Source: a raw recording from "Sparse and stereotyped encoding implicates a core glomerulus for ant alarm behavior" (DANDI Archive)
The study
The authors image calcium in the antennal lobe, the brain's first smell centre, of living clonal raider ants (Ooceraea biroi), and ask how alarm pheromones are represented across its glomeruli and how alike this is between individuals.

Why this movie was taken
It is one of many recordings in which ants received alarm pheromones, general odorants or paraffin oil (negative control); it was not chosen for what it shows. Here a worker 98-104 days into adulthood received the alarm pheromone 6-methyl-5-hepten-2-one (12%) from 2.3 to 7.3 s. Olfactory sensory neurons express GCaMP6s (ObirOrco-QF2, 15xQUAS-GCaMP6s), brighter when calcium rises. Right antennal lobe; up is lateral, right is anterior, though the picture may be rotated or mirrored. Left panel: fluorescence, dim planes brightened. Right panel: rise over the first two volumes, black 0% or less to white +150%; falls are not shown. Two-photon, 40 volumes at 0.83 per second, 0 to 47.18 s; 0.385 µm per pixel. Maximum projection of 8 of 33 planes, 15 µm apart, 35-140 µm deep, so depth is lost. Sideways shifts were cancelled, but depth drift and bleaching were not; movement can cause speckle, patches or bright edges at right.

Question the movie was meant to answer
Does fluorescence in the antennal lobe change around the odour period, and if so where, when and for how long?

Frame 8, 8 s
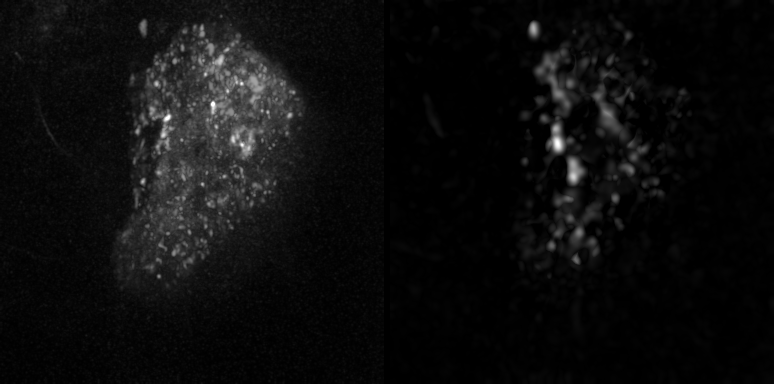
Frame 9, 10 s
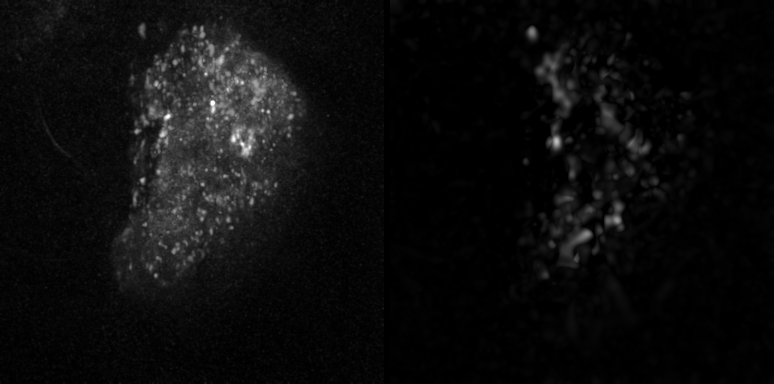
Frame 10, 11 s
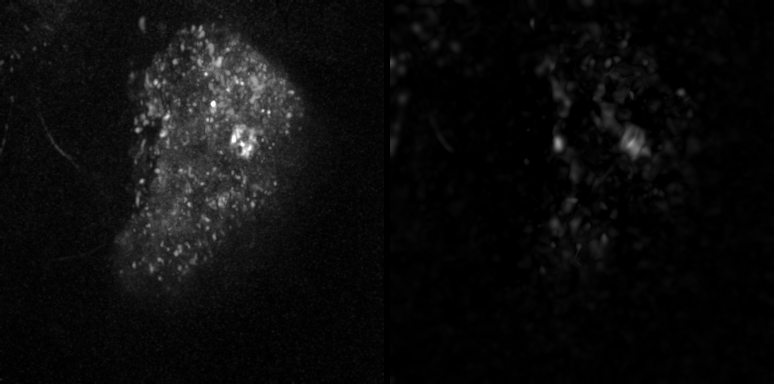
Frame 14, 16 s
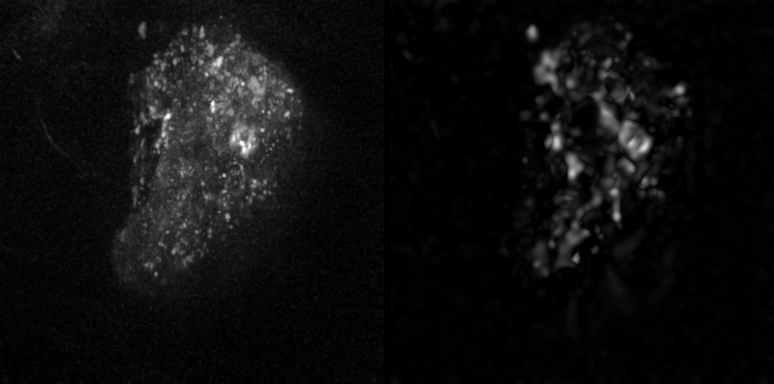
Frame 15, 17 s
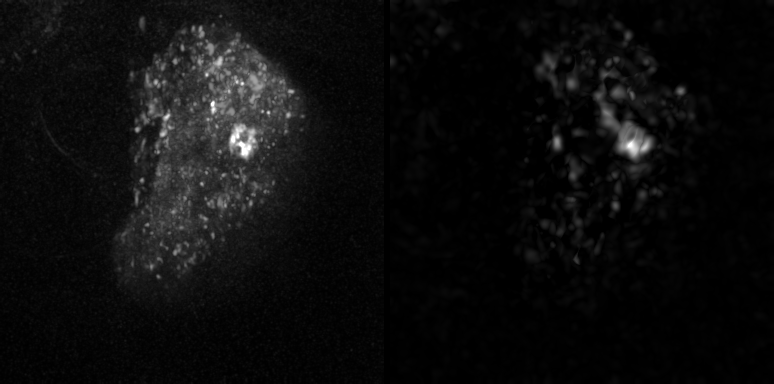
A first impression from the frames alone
One glomerulus turns on after the odour ends, ramps for about 20 s and stays raised for over 35 s. Seen: the knot is hardly present in the change map during the odour. It is flecked at 10 s and a compact block at 11 s, then strengthens in steps to about 31 s and is still bright at 47 s. It stays bright in volumes where nearly everything else goes dark (31-34, 42-44 s), so movement alone is a poor explanation. Known: a brief odour usually gives sensory-axon calcium that rises during or soon after the pulse and then decays, and GCaMP6s decay alone is far shorter than 35 s. Inference: a slow onset with no decay suggests firing that outlasts the stimulus, retained odour, or a slow spontaneous up-state. The notes report the knot was already bright before the odour in this ant's second trial, which fits a long-lived active state as well as an odour response.

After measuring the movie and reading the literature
One scent spot stays lit after alarm scent
In one ant given a five-second puff of an alarm scent, the scent nerve endings in one small spot of the brain lit up slowly and stayed bright to the end of a 47-second film, and a spot in a similar place also rose and outlasted the puff in two of two other ants, though less strongly.

Tests this claim still needs: paraffin trials, trial order, depth-registered planes and a measured odour pulse. None was available, so the odour link is inferred and the mechanism untested.

Seen: in this film one glomerulus-sized block rises to 2.2 times baseline, averaged over about 23-45 s, and is still at 2.15 in the last usable volumes. No disc elsewhere in the lobe exceeds 1.13. The rise is present without normalisation. Saturation clips the plateau, and the last frame is a focus jump.

'After the odour ends' needs trimming. The first rise is at 6.0-7.3 s, within the pulse, and late responses are usual here: the laboratory takes volumes 1-5 as baseline and 9-14 as peak. The unusual part is the slow climb and missing decay.

A compact block in a similar place rises and remains raised in 2 of 2 other ants given 6-methyl-5-hepten-2-one (1.43 and 1.67 times). One falls to 59% of its change-map peak; the other reaches threshold only at volume 13. Those discs were placed after seeing the rise. This ant's repeat is weak: 1.27 times after lobe normalisation, but back to its start without it, and the cleft edge changes more. In its hexanol film the block only fades (0.73). The heptanol film was not measured at a matched place.

The hexanol spot in this ant falls to 7% of its change-map peak, which suggests persistence is not general. That contrast weakens if the spot is divided by its fading lobe, so I do not lean on it.

Depth drift is the main artefact risk, as sampled planes lie 15 um apart and the block is about 10 um wide. Volume 4, before the rise, resembles volumes 20-22 in its surroundings (r about 0.92), yet the block is 103 against 177-183. Cross-film matching agrees but is weak. Maximum projection could merge neighbours and inflate amplitude; it is unlikely to create this local doubling.

Carry-over between trials is not supported: block-to-surround contrast at frame 1 is similar in all three films of this ant (1.86, 1.92, 1.80).

Slow receptor shut-off is documented in flies, where some odorants keep a receptor neuron firing for minutes (PMC4735300), and ant projection neurons can show prolonged components. Lingering odorant would look the same here. The source paper could not be opened; its title suggests it covers the responding glomerulus, but whether it notes persistence is unknown. I score it as a real, probably odour-driven event of a known kind.

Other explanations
1) Depth drift brings an always-bright glomerulus into a sampled plane (about 10%). For: planes are 15 um apart and the knot is about 10 um wide; a steady drift component of the surroundings tracks the rise, r=-0.93, although any two slow trends would. Against: frame 4, before the rise, matches f20-22 at r 0.91-0.92 in its surroundings, yet the knot is 103 vs 177-183 (neighbouring frames mostly correlate 0.91-0.96, so this match is good but at the low end). Knot/surround in this film is 3.1 where the best-matched hexanol frames give 1.6-1.75 (cross-film r only 0.77-0.78).
2) Spontaneous up-state unrelated to the odour (about 15%). For: no paraffin control; onsets spread over f6-f13; the knot looks bright from frame 1 in the two other films of this ant. Against: it rises in all 4 films with this odour and falls in the hexanol film.
3) Odorant lingering in tubing or on the antenna (about half of the odour-driven probability, as cause of the persistence): 12% ketone, delivery unmeasured. The hexanol film is another compound and another glomerulus, so it does not exclude this.
4) Slow GCaMP6s decay alone (under 5%): it cannot make the signal climb for about 15 s after the pulse; the hexanol spot decays in the change map, one spot only and measure-dependent.
5) Bleaching or display scaling (under 1%): wrong sign, one fixed contrast.
Projection: the left panel is a maximum over 8 of 33 planes with dim planes brightened up to 5-fold, and the change map takes the largest dF/F of any plane. These could merge stacked glomeruli, inflate amplitude and turn drift into apparent rises, so size and singleness are not firm. They are unlikely to make a twofold left-panel rise confined to one block, but raw planes were not available to prove it.

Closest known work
Nearest: PMC4735300 (opened, passages): a 0.5 s pulse of certain odorants gives Drosophila Or42b neurons tonic firing for minutes, receptor-specific. Same: odorant-specific persistence of sensory neurons far beyond the pulse. Differs: spikes, fly, prompt phasic onset, residual odorant argued against; here it is calcium, and residual odorant is not excluded. Left as new: only the case (adult clonal raider ant, an alarm pheromone, a slow ramp and over 35 s in one film). PMC2841603 (opened): Camponotus fellah projection neurons, 1 s odours, some maxima after the stimulus and some prolonged tonic components; differs: output neurons, general odours, several seconds. PMC5960692 (opened): 'prolonged' and 'off' calcium responses in fly sensory axons after 10 s odours. PMC11265976 (opened): same species, indicator and method; no time course for this odour. PMC3121771 (opened) and PMC9941220 (opened): nothing comparable in the passages returned. PMC13733831 (abstract only): spontaneous sensory-neuron events in pupae, not adults.

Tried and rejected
Depth drift as sole cause: tested by neighbourhood matching and cross-film matching (weak). Carry-over between trials: dropped, because frame-1 knot/surround ratios are alike in all three films of this ant. A tightly shared onset at frames 6-8: dropped, because one ant reaches 3 SD only at f13. A second candidate at the cleft of this film: change-map speckle, raw signal falls. The late spot near (102,272) rises in the change map but not in the raw trace, so the change map alone is not enough. The cleft edge in this ant's other films rises late and stays up with both odours (from 11 s and 17 s), so a late sustained rise is not by itself odour-specific. One film has a second hot spot next to its block, (168,237), and another has an early spot at (100,149), so the response there may not be one glomerulus. The heptanol film shows a bright cluster from frame 1 in a roughly similar place, unmeasured. One script failed on the hexanol film and was rerun without that step.

